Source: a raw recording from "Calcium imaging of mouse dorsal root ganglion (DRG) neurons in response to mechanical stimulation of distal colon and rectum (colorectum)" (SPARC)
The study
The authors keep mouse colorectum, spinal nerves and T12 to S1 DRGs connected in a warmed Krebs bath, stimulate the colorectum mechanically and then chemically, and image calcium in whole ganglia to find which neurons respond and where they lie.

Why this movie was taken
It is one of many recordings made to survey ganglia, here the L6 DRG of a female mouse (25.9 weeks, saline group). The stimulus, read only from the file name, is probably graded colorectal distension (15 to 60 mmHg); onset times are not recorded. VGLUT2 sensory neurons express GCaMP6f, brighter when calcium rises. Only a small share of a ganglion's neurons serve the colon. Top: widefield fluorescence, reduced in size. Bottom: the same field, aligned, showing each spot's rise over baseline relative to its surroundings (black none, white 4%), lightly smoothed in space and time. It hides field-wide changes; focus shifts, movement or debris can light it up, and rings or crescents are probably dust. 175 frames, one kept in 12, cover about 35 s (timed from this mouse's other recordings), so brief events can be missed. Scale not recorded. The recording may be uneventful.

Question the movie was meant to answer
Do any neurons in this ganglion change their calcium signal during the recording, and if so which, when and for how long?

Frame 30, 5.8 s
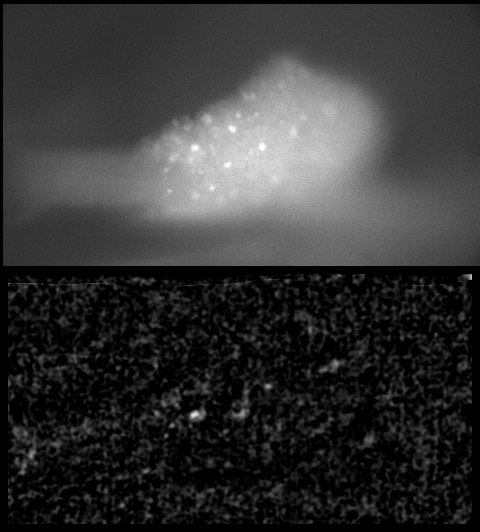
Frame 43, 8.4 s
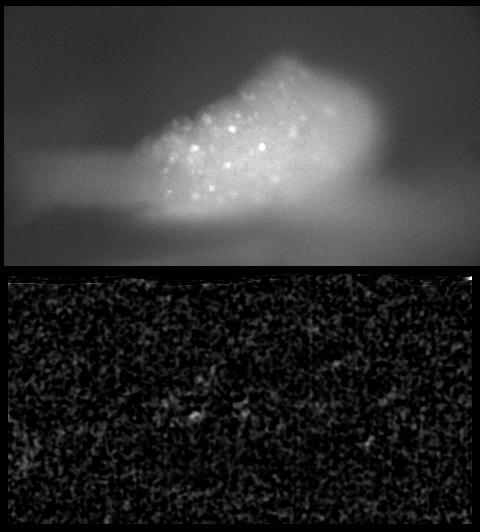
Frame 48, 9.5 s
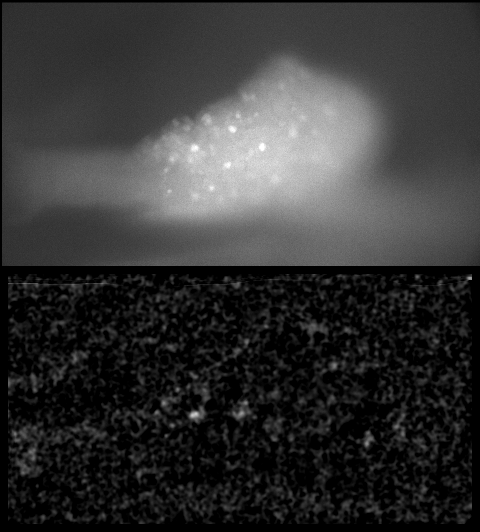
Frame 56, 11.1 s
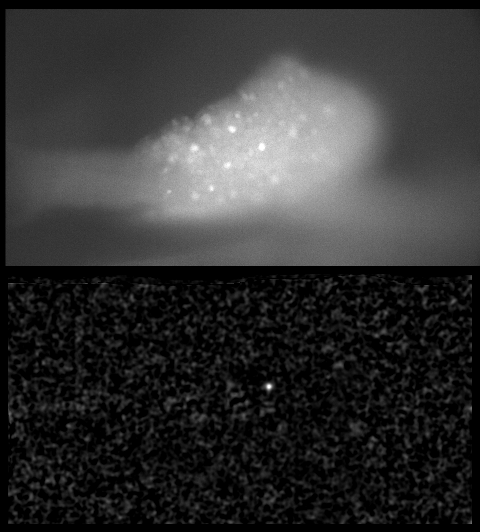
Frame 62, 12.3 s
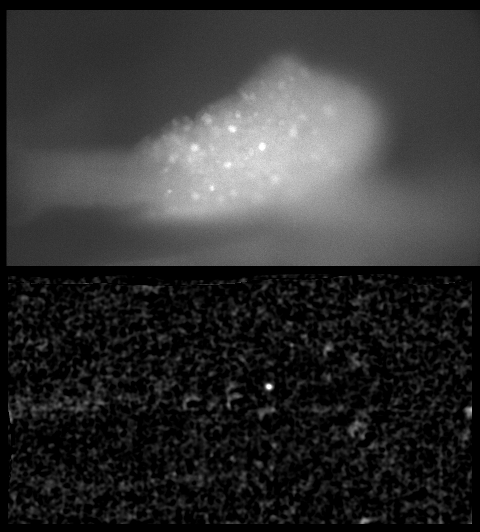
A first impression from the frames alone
This neuron's four onsets each follow a tissue shift, including two returns, so it may signal changes or release of stretch. The summary treats this cell as not following the steps, but its onsets may follow the edges of the steps. In the frames it brightens at about 5.2 s (0.8 s after the first outward shift), 10.1 s (about 0.7 s after the first return), 25.2 s (about 1.4 s after the fourth outward shift) and 29.4 s (about 0.5 s after the fourth return). If the shifts mark distension, it could be an afferent sensitive to stretch onset and release, or one driven by gut-wall contraction after release. Caution: windows of 1.4 s after the eight edges cover about 40% of the stepped period, the idea is post hoc, and the third step's edges produce no visible onset.

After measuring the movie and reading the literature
Sensory neuron fires near some gut-stretch changes
One nerve cell in a mouse sensory ganglion brightened soon after five of eight probable gut-stretch changes, including two of four releases, in a single recording; the timing is closer than chance in some tests made afterwards, but it ignored the other three changes, was not repeated, and its cause is untested.

Does one neuron in the L6 ganglion signal changes in gut stretch? The tests that would settle it could not be run: there is no pressure log, no stimulus-free recording, no muscle relaxant and no repeat in this focal plane. The tissue shifts form four 5 s moves, matching the method paper's 5 s steps of 15 to 60 mmHg. Reading them as distension is an inference.

The brightenings are real. The cell rises at about 5.0, 9.9, 24.8 and 29.1 s, four of four as the first reader said, by 3 to 6% at one fixed point, and stands above 299 control spots. Processing is unlikely to produce this: the rises last seconds and appear in the top panel, though one frame in 12 limits timing to about 0.2 s.

Counted by edge, activity rises after 5 of 8: three of four outward and two of four return. The second return and both edges of the third step are blank. Saturation could hide two of these but not the third return, when the cell was already dim. The largest event lasts about 9 s, across a step, a release and a gap, which does not look like a brief change signal.

Is the timing chance? The evidence is mixed. A blind onset rule puts 3 of 4 onsets near edges, p 0.027 to 0.093. A test on the whole trace is stronger: for a window 0.9 to 1.9 s after edges, no circular shift matched the real alignment under two of three baselines, and random step trains gave p 0.006 to 0.011. With a 0.3 to 1.0 s window nothing remains (p 0.20 to 0.85). Returns alone give p 0.063. All were chosen after looking, without correction, in one cell.

Other planes pull both ways. A different Lyr3 cell is active before any step and fires mid-step at 15.3 s, without edge locking, so irregular activity exists here. Yet it shares onsets near 5 and 10 s, and the two detrended traces from separate runs correlate 0.43, above every shift; the undetrended correlation of 0.50 has p 0.098. A shared gut event after the first small step, such as a contraction, would fit. The cell itself was not seen active in 0 of 3 other planes, which may simply miss it.

I now put step-related activity of unknown mechanism at 55% (contraction 28%, change sensing 22%, tonic coding 5%), unrelated irregular firing at 40%, and artefact at 5%. Change or release sensing is thus possible but not shown. The nearest work, PMC6513768, classifies 791 colorectal afferents by pressure threshold and, in the passages read, describes no such cell. What is left as new is one cell's timing.

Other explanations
(1) Irregular ongoing firing unrelated to the steps, about 40%. For: 3 of 8 edges blank; one event lasts about 9 s across a step, a release and a gap; blank on repeat in Lyr3; another cell in this ganglion (Lyr3 x=312, y=106) is active at t=0 before any step, fires at 15.3 s, 4.1 s after the last edge, then falls silent in steps 3 and 4, with no edge locking (p 0.28-0.52). Against: timing tests above, and no clear event in the roughly 4 s before the first step or after 32.5 s. No stimulus-free recording of this cell exists. (2) Change or release sensing, 22%: short delays, 2 of 4 returns; against, the second and third returns are blank and the main event is not brief. Indicator saturation could hide edges at 15.9 and 17.4 s, not 22.4 s, when the cell was near 2%. (3) Contraction-driven, 28%: varied delays and durations, and two cells in separate runs share 5 s and 10 s onsets; no contraction or pressure trace. The 2021 recipe lists no nifedipine; in the 2019 paper it is listed in the dissection perfusion. (4) Tonic step coding, 5%: correlation with steps 0.40 and higher steps evoke less. (5) Focus, motion or dust artefact, 5%: compact on one cell and above control spots, but edges coincide with motion; the 29 s event (z 3.4 from before the edge, against z 9.5 for the same position at later times) is the most exposed.

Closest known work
PMC6513768 (opened), nearest: mouse colorectum-L6 DRG, GCaMP6f, the same kind of graded 5 s distension, 791 afferents in four threshold classes. Same stimulus and tissue; the passages read describe no cell with rises at both step onset and release. PMC7991386 (opened): same method and classes. PMC11017743 (opened): spontaneous calcium transients in mouse L4 DRG in vivo, about 7.9% of neurons in saline controls; same kind as the irregular rival, but GCaMP6s and no gut stimulus. PMC3791392 (opened): stretch-evoked firing of colonic endings with muscle paralysed, the control missing here. PMC13254814 (opened): bladder afferent classes; no release response in the passages read. Left as new: only the mixed onset-and-release timing of one cell. Searches for off responses found no direct match; this does not show absence.

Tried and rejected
Excerpting and processing: the lower panel is smoothed and clips at 4%, so timing came from the top panel, which is still reduced, 8-bit, realigned and one frame in 12 (0.2 s). This can move an onset by about 0.2 s and miss brief events; it is unlikely to make 3-6% rises lasting seconds in one cell. Same cell elsewhere: match 0.81 (Lyr3), 0.59 (Lyr2), 0.36 (Lyr1); largest smoothed swing near its Lyr3 site 2.2% against controls of 1.1-3.1% (10th to 90th percentile) and 7.5% in the main movie. Two brief Lyr3 blips at 10.3 and 31.6 s reach 1.1 and 2.1-2.4 map standard deviations, not counted. The Lyr3 cell at (312,106) lies about 47 pixels from the registered site, and the main movie is silent there. Positive control: two Lyr3 step-following cells pass an outward-edge test (p 0.046, 0.006) but fail the all-edge sum (p 0.47, 0.24), as expected for cells that fall at release. My first version favoured unrelated firing at 55%; checks went against that.

